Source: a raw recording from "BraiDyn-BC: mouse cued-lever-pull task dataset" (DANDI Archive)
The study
A data collection linking cortex-wide calcium activity to movement and behavioural change. Over 15 sessions, 25 water-restricted, head-fixed mice learned to pull a lever with the right forelimb within 1 s of a tone and hold it for water.

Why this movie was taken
It is one routine excerpt, not chosen for its content. Male VGluT1-Cre::Ai162 mouse, 120 days old, awake; GCaMP6s in excitatory neurons, wide-field through intact skull (population signal, not single cells). Olfactory bulbs top, visual cortex bottom, left hemisphere left. Left panel: blue-excited fluorescence, fixed contrast. Right panel: blue minus violet dF/F against each pixel's 25th percentile, -4.7% (black) to +27.0% (white); some blood-flow signal remains on vessels. Each frame averages 9 raw frames, about 0.3 s; 0 to 59.4 s; no scale. Tones (0.2 s): rewarded pull 3.8, 10.7, 26.5 s; pull too short 19.5, 39.5, 50.8 s; missed 45.1, 56.5 s. Water: 4.6, 11.3, 27.2 s. Lever pulled 4.2-6.5, 10.9-14.0, 14.6, 19.7-21.5, 26.8-29.6, 33.6-34.5, 39.8-40.2, 51.4, 52.1 s. Lick contacts accompany most pulls, also 55.2-58.9 s.

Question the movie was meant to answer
Does activity across the dorsal cortex change around tones, pulls, licks and water, where and when, and does it differ between trial outcomes or occur outside trials?

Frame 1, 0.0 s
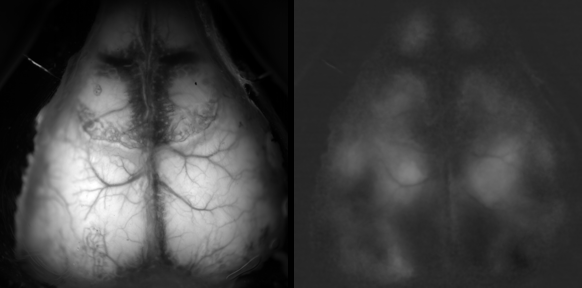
The dorsal cortex of this awake mouse works as a set of linked sensory, motor and association areas in two hemispheres joined by the corpus callosum, with the olfactory bulbs in front. Excitatory neurons carry GCaMP6s, which brightens when spiking and synaptic input raise their calcium. Each pixel therefore pools many cells and their processes, and GCaMP6s decays slowly enough to blur activity over about a second. The task should recruit this network in turn: auditory input from the tone, motor and somatosensory cortex for the right forelimb (mainly left hemisphere, by crossed pathways), then orofacial areas for licking and water. Comparing rewarded, too-short and missed trials asks which activity follows the cue, the movement or the outcome.

The cortex is now 3.8 s before the first tone, with no lever pull or lick logged, yet it is not silent. Activity is moderately above baseline in roughly paired patches beside the midline, probably hindlimb and trunk somatosensory cortex and reaching toward the forelimb area, and more weakly in frontal cortex and the bulbs. Posterior medial cortex is mostly near baseline, apart from a patch in left visual cortex. This bilateral pattern fits spontaneous activity or a posture or limb movement: the body-load sensor reads 0.7 of its session average over the first 2 s, so the mouse is not fully still. The dark branching lines are vessels absorbing light.

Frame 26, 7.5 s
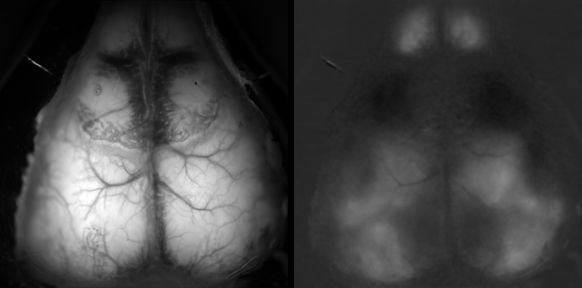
The cortex answers its first rewarded trial with a broad bilateral rise that starts before the water. Left visual cortex and a right lateral patch, probably whisker cortex, are already climbing between 3.0 and 3.6 s, before the tone, while the hindlimb-trunk patches have faded from their opening level. By 4.2 s, at pull and lick onset, frontal, somatosensory and visual cortex have all risen on both sides, 0.4 s before water. Visual cortex peaks highest (15–20% near 4.8 s), while medial posterior cortex, probably retrosplenial, rises less. Reward therefore cannot start the rise, though tone, pull and licking remain too close to separate. The lack of a clear left-sided forelimb focus suggests that arousal, licking and whole-body movement add to the pull command; body load is high (1.9 times average) from 4 to 8 s.

Activity then retreats unevenly. Visual cortex falls by 6.3 s but partly recovers by 7.5 s, while the hindlimb-trunk patches stay raised. By 7.5 s, after lever release, frontal cortex is below baseline as the bulbs brighten, perhaps with changed sniffing. The bright midline from 4.2 to 6.6 s follows the venous sinus. It appears as soon as the lever moves, so it is probably movement-related vessel residue rather than neuronal calcium.

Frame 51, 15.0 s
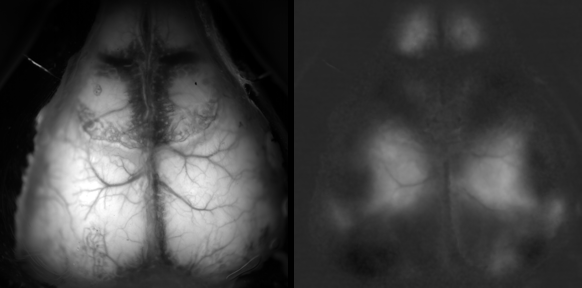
The cortex repeats, in its second rewarded trial, a broad bilateral rise that narrows to a few areas. Activity first collapses almost everywhere by 8.7 s. By 9.9 s, before the tone, frontal cortex and a left lateral patch, probably whisker or face cortex, have risen modestly, outside any logged pull.

The broad rise begins by 11.1 s, just after pull onset at 10.9 s; almost nothing changes at 10.8 s, when the tone has just begun. Frontal, somatosensory and, more weakly, visual cortex are raised at 11.4 s. Visual cortex then falls to or below baseline during the hold, while the paired hindlimb-trunk patches strengthen and stay near their peak from 14.7 to 15.0 s. Body load is among its highest here (2.7 times average at 12–14 s, 1.7 at 14–16 s), so body movement or limb feedback probably sustains them; GCaMP6s decay cannot make them grow.

The brief extra pull at 14.6 s adds a one-sided event: left forelimb-region cortex jumps from about 9 to 13% at 14.7 s while the right stays near 10%. This is the side expected for right-forelimb control or feedback, though it is a single event riding on bilateral activity. The bulbs brighten too, as after the first trial, perhaps with sniffing.

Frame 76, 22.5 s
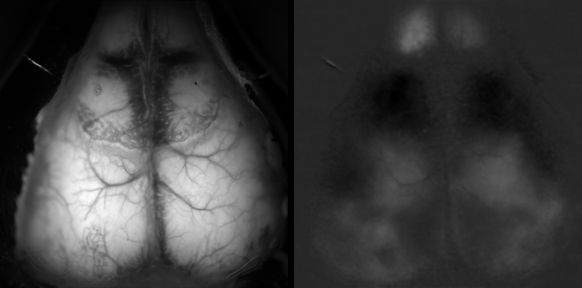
The cortex gives its broad bilateral response without water. In this too-short trial, frontal, somatosensory and visual areas are raised at 20.1 s, just after tone and pull onset, so reward delivery is not required; sound, movement, arousal and the logged licking remain candidates. The lateral patches, probably whisker cortex, jump first: at 19.5 s, around the tone, the left goes from 3 to 10% and the right from 4 to 9%, while hindlimb-trunk cortex is still at baseline. A response to the tone, or whisking triggered by it, is possible here, but no such jump came with the 10.7 s tone.

The left hemisphere then shows a distinct medial focus, about twice as strong as the right at 20.1 s (15 against 8%), which earlier trials lacked. This side fits right-limb control or feedback, though the focus may lie in hindlimb rather than forelimb cortex. By 21.3 s, near the end of the pull, medial activity is bilateral and visual cortex has fallen. At 22.5 s, a second after release, the hindlimb-trunk patches have faded and frontal cortex is below baseline, while the bulbs, dim at 20.1 s, brighten again. Body load falls in step, from 2.2 times average at 20–22 s to 0.8 at 22–24 s.

Before the tone, those patches had dimmed by 17.4 s; lateral bands, probably face and whisker cortex, and left visual cortex then rose by 18.6 s, with no pull logged.

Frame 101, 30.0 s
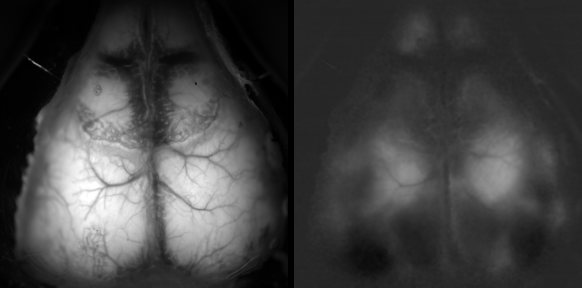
The cortex produces a large visual surge between trials, then switches to a frontal-retrosplenial state before the third rewarded trial. The hindlimb-trunk patches reach baseline by 23.7 s, leaving mainly paired visual patches. At 24.3 s, with no tone, pull or lick logged, visual cortex surges on both sides to about 16%, joined by retrosplenial cortex (about 7%) and weakly by frontal cortex, while the hindlimb-trunk areas sit slightly below baseline. By 25.2 s visual cortex has collapsed below baseline. This matches the strength of the first trial's visual response, and body load is only 0.2 times average at 24–26 s, so an internal event, an eye movement or an arousal shift is likelier than body movement.

Strips beside the posterior midline, probably retrosplenial cortex, rise again at 26.1–26.4 s beside modest frontal activity, while somatosensory cortex is below baseline. This begins before the tone, so it is not a tone response; the low load fits stillness or waiting.

Frontal cortex then climbs to about 8% by 26.7 s and 11% by 27.0 s, starting before the water at 27.2 s. By 28.8 s activity concentrates in the hindlimb-trunk patches, similar in peak strength on the two sides but broader on the right, while visual cortex drops and the bulbs brighten. Body load peaks at 2.7 times average, so posture or whole-body movement fits better than right-forelimb drive alone. The patches persist at 30.0 s.

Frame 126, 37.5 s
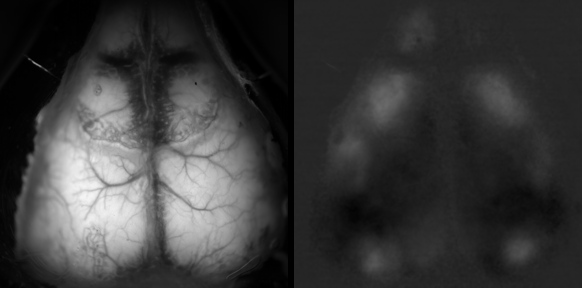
The cortex runs through its pull sequence without a tone or water, and starts before the lever moves. After the rewarded trial the hindlimb-trunk patches fade, the left sooner than the right, and by 32.4 s most areas are near baseline, with visual cortex below it. At 33.0–33.3 s the lateral bands, probably whisker and face cortex, and frontal cortex are already rising on both sides, 0.3–0.6 s before the uncued pull and its lick contacts at 33.6 s. In other mice, widefield activity also changes before self-initiated lever pulls (PMC9671502), so preparation is possible; whisking or an unlogged movement could also lead. Left visual cortex joins around pull onset. At 35.1 s, after release, activity has shifted to the paired hindlimb-trunk patches, as body load reaches 1.9 times average.

Neither cue nor reward is therefore needed for this sequence, and lick contact cannot start it. The similar strength of the two sides again argues against right-forelimb drive alone. The bright midline and its branches at 33.6 s are probably vessel residue.

Frontal and lateral cortex then drop well below baseline by 36.3 s while the bulbs stay bright. By 37.5 s paired frontal, left lateral and visual patches have rebounded, 2 s before the next tone. Unlike the earlier pre-tone state, retrosplenial cortex is not clearly raised, so a single "waiting" pattern looks unlikely.

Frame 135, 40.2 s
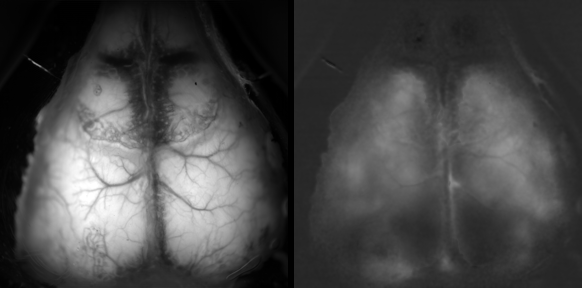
The cortex enters its second too-short trial with frontal and lateral areas already active, then spreads that activity across most somatosensory cortex around the brief pull. Frontal and lateral bands, the latter probably whisker and face cortex, strengthen on both sides at 38.4 s, before the tone and with no pull or lick logged. Frontal activity peaks at 38.7 s (12–14%), slightly above its later peak during the trial (9–12%), so the frontal areas need no cue or movement of the lever to reach trial strength. By 39.0 s the left lateral band has fallen below baseline while the right persists, and frontal activity has weakened and shifted toward the midline, perhaps from face and lick-related motor cortex to secondary motor cortex. The bulbs dim at the same time.

The left lateral patch returns at 39.6 s, around the tone. By 40.2 s, at pull's end, frontal and somatosensory cortex are raised bilaterally without water; probable retrosplenial cortex stays low and visual activity is modest. The distinct left medial focus of the first too-short trial does not recur, so that asymmetry is not a reliable mark of right-forelimb drive or failure. Movement, arousal, the brief licking at 39.9–40.1 s and sound remain possible causes; the bright midline is probably vessel residue.

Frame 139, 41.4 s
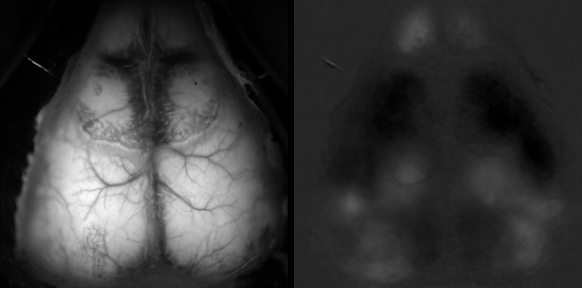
The cortex shuts down from front to back after the failed pull, repeating the post-movement sequence even though this pull lasted only about 0.4 s. Frontal activity is already falling at 40.5 s, while the paired hindlimb-trunk patches strengthen, more broadly on the right. By 40.8 s frontal cortex is near baseline, and by 41.4 s both frontal areas and the lateral bands, most sharply the right, are well below it. The hindlimb-trunk patches only dim, which fits body movement or limb feedback outlasting the motor drive; body load is 1.3 times average at 40–42 s.

The frontal dip is deep: only about 3% of the recording is lower at these sites. The baseline is each pixel's lower quartile rather than a measured resting level, so the dip shows unusually low activity, probably reduced firing, without showing how far below rest it lies; delayed, incompletely corrected blood flow could deepen it. The bulbs brighten as frontal cortex falls, the left first and more strongly, perhaps with sniffing. A small left posterolateral focus, possibly posterior whisker or association cortex, and paired visual patches persist. Similar frontal drops followed rewarded and uncued pulls, so this one is not specific to missing water.

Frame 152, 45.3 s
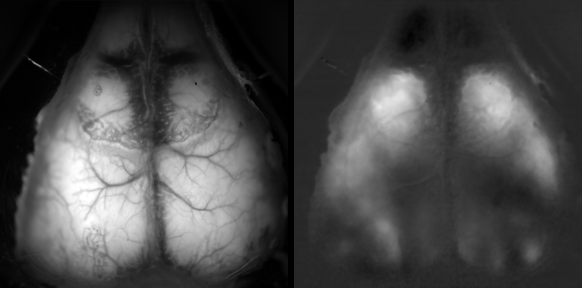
The cortex mounts its strongest frontal response so far in a trial that the mouse will miss, so a large frontal rise does not guarantee a pull. Frontal activity is already modestly raised at 44.7–45.0 s, before the tone. By 45.3 s, just after tone onset, it surges to about 20% on both sides together with the lateral bands, probably whisker and face cortex, while the hindlimb-trunk areas stay near baseline. A tone response added to an ongoing rise is plausible, but this mouse's frontal cortex also surges to 15–20% in a separate resting recording without tones, so the timing could be coincidence. No lick contact is logged and body load is low (0.4 times average), which leaves orienting, whisking, tongue or jaw movement short of contact, or a suppressed pull. The bulbs are now below baseline.

Outside trials, the cortex also runs a weaker version of the pull sequence with no pull logged. Frontal and left lateral activity at 42.6 s gives way to weak hindlimb-trunk and bulb activity at 43.2 s, then to deep lateral suppression by 44.1 s. Lever movement is therefore not required; a small body movement or an internal rhythm could drive it, since body load at 42–44 s is only 0.4 times average. Visual cortex also drops sharply at 44.7 s, then partly recovers.

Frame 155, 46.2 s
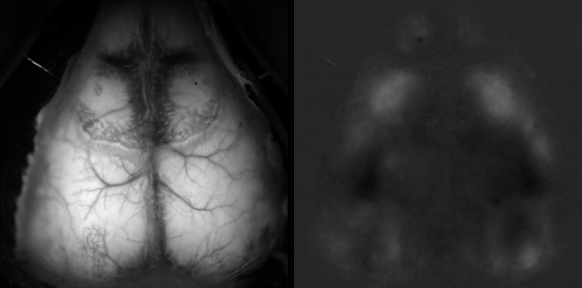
The cortex lets its frontal surge collapse without a pull, and the hindlimb-trunk stage that followed earlier pulls does not appear. Frontal and lateral activity weakens slightly by 45.6 s, then drops steeply by 45.9 s, within the 1 s response window. The hindlimb-trunk areas stay near or slightly below baseline throughout, while body load is low (0.4 times average at 44–46 s). This supports linking their usual late activity to body movement or limb feedback, though one missed trial cannot prove it, and they were weakly active at 43.2 s without a logged pull.

The retreat is selective. By 46.2 s medial frontal cortex is at or slightly below baseline, while paired anterolateral frontal patches remain modestly active (about 6%). In other mice, anterior lateral motor cortex holds a plan for licking (PMC8285666), so preparation or orofacial movement is possible, but no lick contact is logged here. Paired lateral areas, probably whisker cortex, are below the lower-quartile baseline, which fits reduced firing. Weak visual patches persist, strongest at a right posterolateral focus, and the bulbs recover to slightly above baseline as frontal activity falls.

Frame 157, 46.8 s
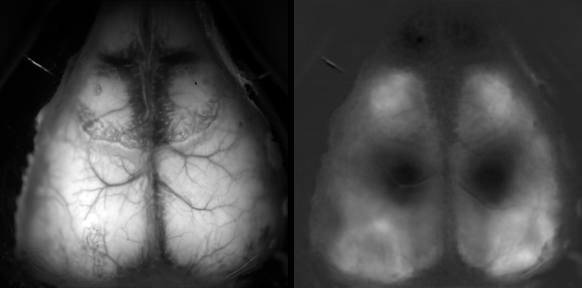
The cortex rebounds from the missed trial at its two ends while the body-related cortex between them stays quiet. Visual cortex surges on both sides by 46.5 s, just after the response window closes, spreading from the weak patches already present and strongest in the right posterolateral focus. Frontal activity, still modest, follows by 46.8 s, filling in toward the midline, and retrosplenial cortex rises to about 7%. This posterior-to-anterior order reverses the earlier front-first retreat.

The suppression also moves. Lateral, probably whisker, cortex recovers while the hindlimb-trunk areas dip to about 2% below baseline, standing out as paired troughs beside active neighbours, the opposite of their usual state after pulls. Opposing changes in neighbouring areas argue against a global light or blood-flow effect. The troughs fit stillness, since body load is only 0.3 times average at 46–48 s. The pattern closely resembles the visual-retrosplenial surge at 24.3 s, which had no trial around it, but with stronger frontal activity. An eye movement, an arousal shift or a spontaneous wave could drive it; an error signal is only speculative. The bulbs fall slightly below baseline, again opposite to frontal cortex.

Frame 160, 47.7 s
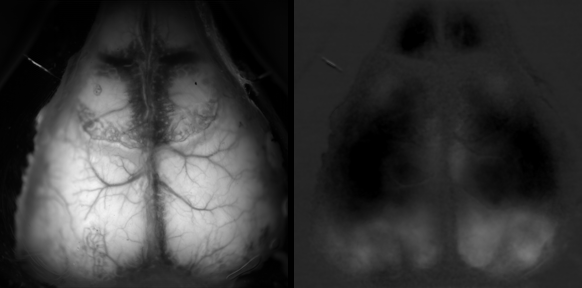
The cortex loses the frontal half of its rebound and keeps the visual half, while suppression spreads from body-related to face-related cortex. Frontal activity weakens slightly at 47.1 s, drops sharply by 47.4 s and is near baseline by 47.7 s, leaving faint anterolateral patches. Lateral areas, probably whisker and face cortex, plunge deepest on both sides, while the centres of the hindlimb-trunk troughs begin to recover. This lateral shift suggests firing is reduced in successive areas, perhaps as whisking or facial movement stops, though incompletely corrected blood flow could deepen the dip.

Visual cortex dims but stays raised, more strongly on the right, so its activity can outlast frontal activity and need not drive it. A narrow strip beside the midline, clearest on the right, also stays weakly active; it may be medial motor or anterior retrosplenial cortex, or vessel residue.

The bulbs sink further as frontal cortex falls, so their opposite relation, noted earlier, is not fixed. No pull or tone accompanies this change.

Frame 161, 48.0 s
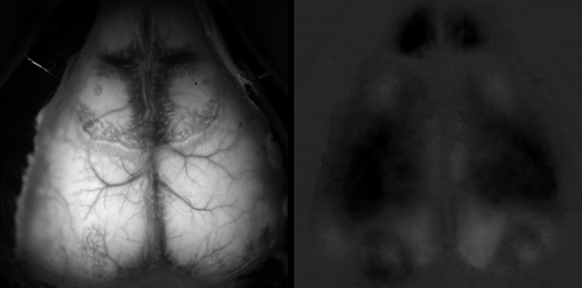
The visual cortex now loses most of its rebound, and unevenly, which shows that the surge was not one uniform state. The posterolateral part, probably primary and lateral visual areas, falls fastest: the left side drops from about 4% to just below baseline in 0.3 s, while on the right only a weak remnant of the bright focus is left. The medial patches, probably medial higher visual areas bordering retrosplenial cortex, dim less and stay slightly raised, more strongly on the right. Differing local input or recurrent drive could make firing outlast its neighbours there. The left dip is too small (about 1% below baseline) to show active suppression.

Meanwhile the rest of the cortex barely changes: the anterolateral frontal patches sit at baseline and the lateral, probably whisker and face, troughs remain almost as deep as before. The network is therefore in a brief low state rather than visibly preparing a movement, and body load (0.3 times average) agrees. The bulbs stay well below baseline. No pull, tone or lick is logged.

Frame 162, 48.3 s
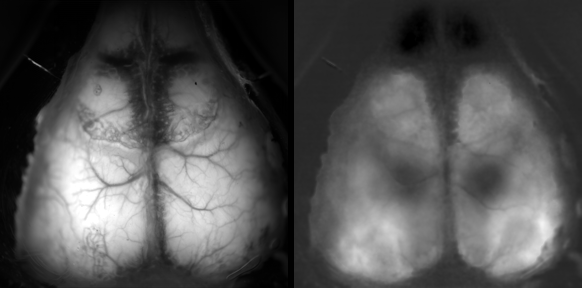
The cortex switches from patchy suppression to near-global excitation within 0.3 s, with no tone, pull, lick or water logged, so an event this large can occur outside trials. Frontal, lateral somatosensory and visual areas all rise on both sides. Visual cortex rises most (to about 17–20%), and its posterolateral parts, which had just faded, now outshine the medial patches that had persisted. On the right the rim is brighter than the centre, so higher visual areas may be more strongly recruited than primary cortex.

The hindlimb-trunk areas recover only to about 3%, standing out as relative troughs, while the bulbs stay well below baseline and the midline sinus stays dark. This selectivity argues against a lighting or blood-flow artefact. The speed fits synchronous firing, probably through shared thalamic, neuromodulatory or long-range cortical drive. Body load is low (0.3 times average at 48–50 s), so vigorous body movement is unlikely; a sudden arousal shift, facial movement or rebound from the preceding suppression could trigger it.

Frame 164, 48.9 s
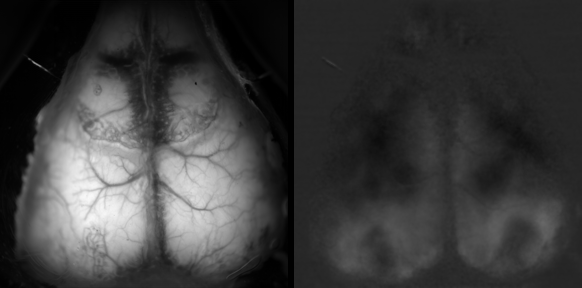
The cortex ends its untriggered burst almost as abruptly as it began, with no tone, pull or water logged. Activity weakens moderately by 48.6 s, then collapses by 48.9 s, leaving frontal cortex near baseline and lateral bands, probably whisker and face cortex, below it. The hindlimb-trunk areas also sink below baseline instead of taking over as after pulls, which again makes vigorous body movement unlikely. A brief shared drive that is withdrawn or inhibited fits this better than sustained behaviour.

Visual cortex retreats from its centre outward: cores near baseline, probably primary visual cortex, sit within weakly active rims on both sides, so surrounding higher visual areas probably fire longer. This refines the 48.0 s account, since lateral visual cortex does not always fade first. Weak strips beside the midline also persist.

The bulbs recover to slightly above baseline, again opposite to frontal cortex. So steep a fall is fast for GCaMP6s, so residual blood-flow or movement signal may contribute.

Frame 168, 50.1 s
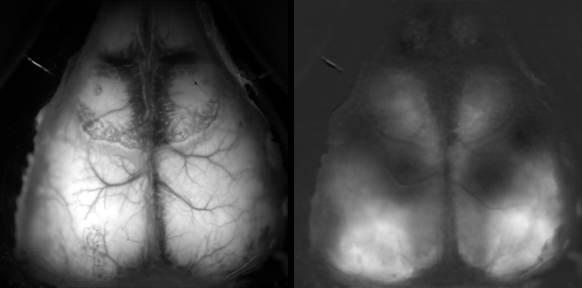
The cortex swings from deep suppression to another posterior-led surge, all before the 50.8 s tone and with no pull or lick logged. By 49.2 s frontal cortex and the lateral bands, probably whisker and face cortex, fall below the display floor on both sides, and they stay there through 49.8 s. The hindlimb-trunk areas are largely spared, so the drop is not a uniform optical change; reduced firing is likely, though residual blood-flow signal could deepen it.

Visual cortex escapes first, the left by 49.5 s and both sides strongly by 49.8 s, now with active cores rather than rims. Frontal and posterolateral cortex follow by 50.1 s, while the hindlimb-trunk areas stay near baseline and a right lateral patch lags below it.

This repeats the visual-first order of the 46.5 s rebound. Surges near 46.8, 48.3 and 50.1 s suggest a slow recurring cycle, perhaps alternating network excitation and inhibition. Body load is only 0.3 times average from 46 to 50 s, so the body is quiet, but drowsiness is not measured and rhythmic facial movement remains possible. Three peaks are too few to establish a rhythm, and the similar surge at 24.3 s stood alone.

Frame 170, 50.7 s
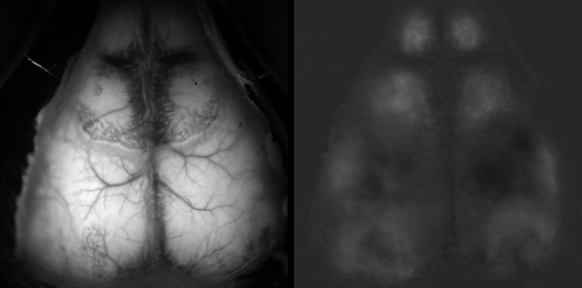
The cortex passes its surge from back to front and then loses it just as the next tone is due. Visual cortex, dominant at 50.1 s, falls steeply by 50.4 s while frontal cortex peaks, the left more strongly, and the lateral bands, probably whisker and face cortex, fill in. By 50.7 s all have weakened, leaving modest frontal patches and faint lateral and visual rims. The staggered peaks suggest a travelling wave or successive recruitment through long-range connections, rather than one synchronous drive. Visual cores again fade before their rims, as at 48.9 s.

The hindlimb-trunk areas stay near baseline, then dip slightly below it on the right, so no strong body-movement pattern appears yet. The bulbs brighten steadily, first alongside the frontal peak and then during its fall, perhaps with sniffing; their drive is at least partly independent of frontal cortex.

The 50.8 s tone therefore meets a falling cortex, unlike the rising state before the 45.1 s miss; no separate tone response is visible yet.

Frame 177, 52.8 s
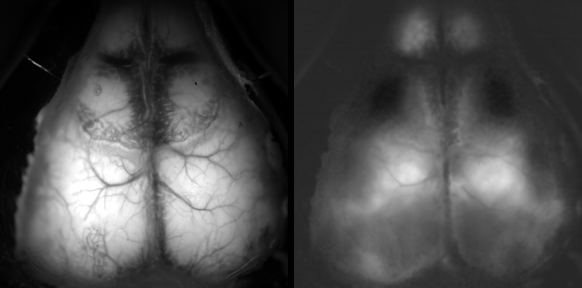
The cortex leaves its posterior-led cycle and enters the body-related state, this time around two brief, unrewarded pulls. The tone meets a collapse already under way: by 51.0 s almost the whole cortex is at or below baseline, lowest in lateral, probably whisker and face, cortex, so no excitatory tone response stands out. The hindlimb-trunk areas begin recovering by 51.3 s, about when the first pull starts, and medial frontal strips join by 51.6 s while visual cortex stays low.

The paired hindlimb-trunk patches then grow to more than 20% by 52.8 s, well past the second pull's onset, with similar strength on both sides. Body load reaches 2.7 times average at 52–54 s, equal to its highest in this recording. Posture, whole-body effort or sustained limb feedback therefore fits better than right-forelimb drive alone, and their return after their absence in the miss supports a movement link.

Anterolateral frontal cortex meanwhile stays about 2% below baseline, a shallow trough made conspicuous by its active neighbours, so these pulls lack the broad frontal rise seen around earlier ones. They are also the only pulls here without lick contacts, so the missing rise may reflect absent licking rather than the pulls themselves. The bulbs stay bright, mostly more so on the left, and visual cortex recovers.

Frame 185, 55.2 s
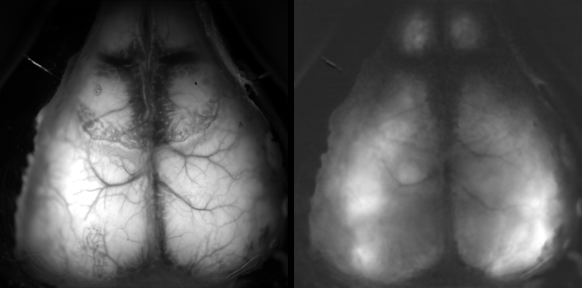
The cortex leaves its body-related state and hands activity over to lateral sensory cortex, with no tone or pull logged. Until 54.0 s the hindlimb-trunk patches stay strong (about 20–25%) and the shallow anterolateral frontal troughs persist, nearly 2 s after the last pull. This outlasts simple GCaMP6s decay, and body load stays high (2.7 times average at 52–54 s, 2.1 at 54–56 s), so sustained posture, body movement or limb feedback is more likely than the pull command itself.

The switch starts by 54.3 s: the frontal troughs fill while the right patch fades and spreads laterally, leaving a compact left focus that weakens later. By 54.9 s lateral bands are bright on both sides. At 55.2 s they are strongest in probable whisker cortex on the left and more posterolaterally on the right, perhaps lateral visual or auditory association cortex. The rise precedes the lick contacts logged from 55.2 s, so whisking, facial movement or arousal could drive it; lick contact alone cannot explain its start. The bulbs become less uneven, though the left stays brighter.

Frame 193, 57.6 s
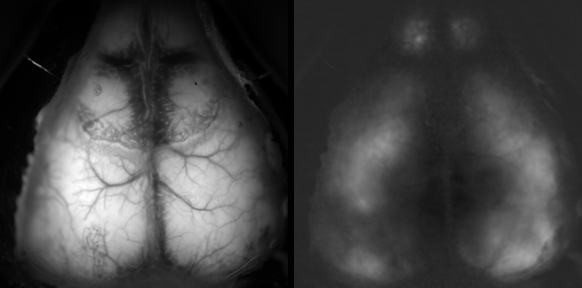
The cortex meets the second missed tone while the mouse is licking, with activity sustained in face-related cortex and withdrawn from body-related cortex. Before the tone, a visual-posterolateral surge builds, reaching the display ceiling on the right and joined by left visual cortex at 56.1 s. It is already falling by 56.4 s, so it is not a tone response; an eye movement, arousal shift or spontaneous wave could drive it.

Frontolateral bands, probably orofacial motor and face or whisker cortex, weaken but persist on both sides through 57.6 s, fitting continued licking and its sensory feedback. No frontal surge like that at the 45.3 s miss follows this tone, so that surge is not a reliable tone or miss response.

The left hindlimb-trunk focus fades by 56.4 s, and medial parietal-retrosplenial cortex falls slightly below baseline by 57.6 s. This miss again lacks the body-related stage, but the fading starts before the tone, and body load at 56–58 s is still above average (1.3). Stillness is therefore not the explanation here; licking may load the sensor without recruiting hindlimb-trunk cortex, so the movement link probably depends on which body part moves. Posterolateral visual patches partly persist, stronger on the right.

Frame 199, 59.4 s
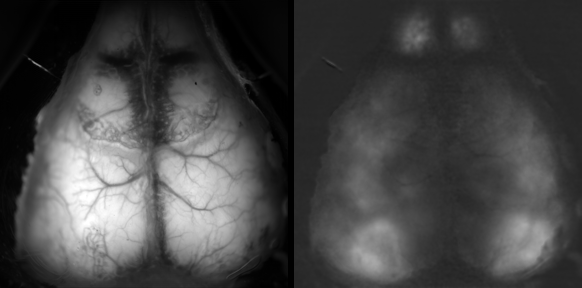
The cortex winds down its lick-related state and passes activity to visual cortex as licking ends. Frontolateral bands, probably orofacial motor and face or whisker cortex, stay strong through 58.5 s, then weaken on both sides from 58.8 s, close to the last lick contacts at 58.9 s, as body load falls to 0.4 times average. This fits fading orofacial drive and feedback, though the activity began before licking and some persists at 59.4 s.

Visual cortex follows its own course: the right brightens briefly at 57.9 s and then falls, while the left core sinks slightly below baseline by 58.5 s. The left begins to recover at 58.8 s, the right overtakes it at 59.1 s, and the two sides are nearly equal by 59.4 s. This comes later after the tone than the first miss's 46.5 s surge, so an eye movement, arousal shift or internal cycle is likelier than a fixed miss signal.

Medial parietal-retrosplenial suppression lifts, but the hindlimb-trunk areas stay weak on both sides (about 3%), so this miss too lacks the strong body-related stage seen with pulls.

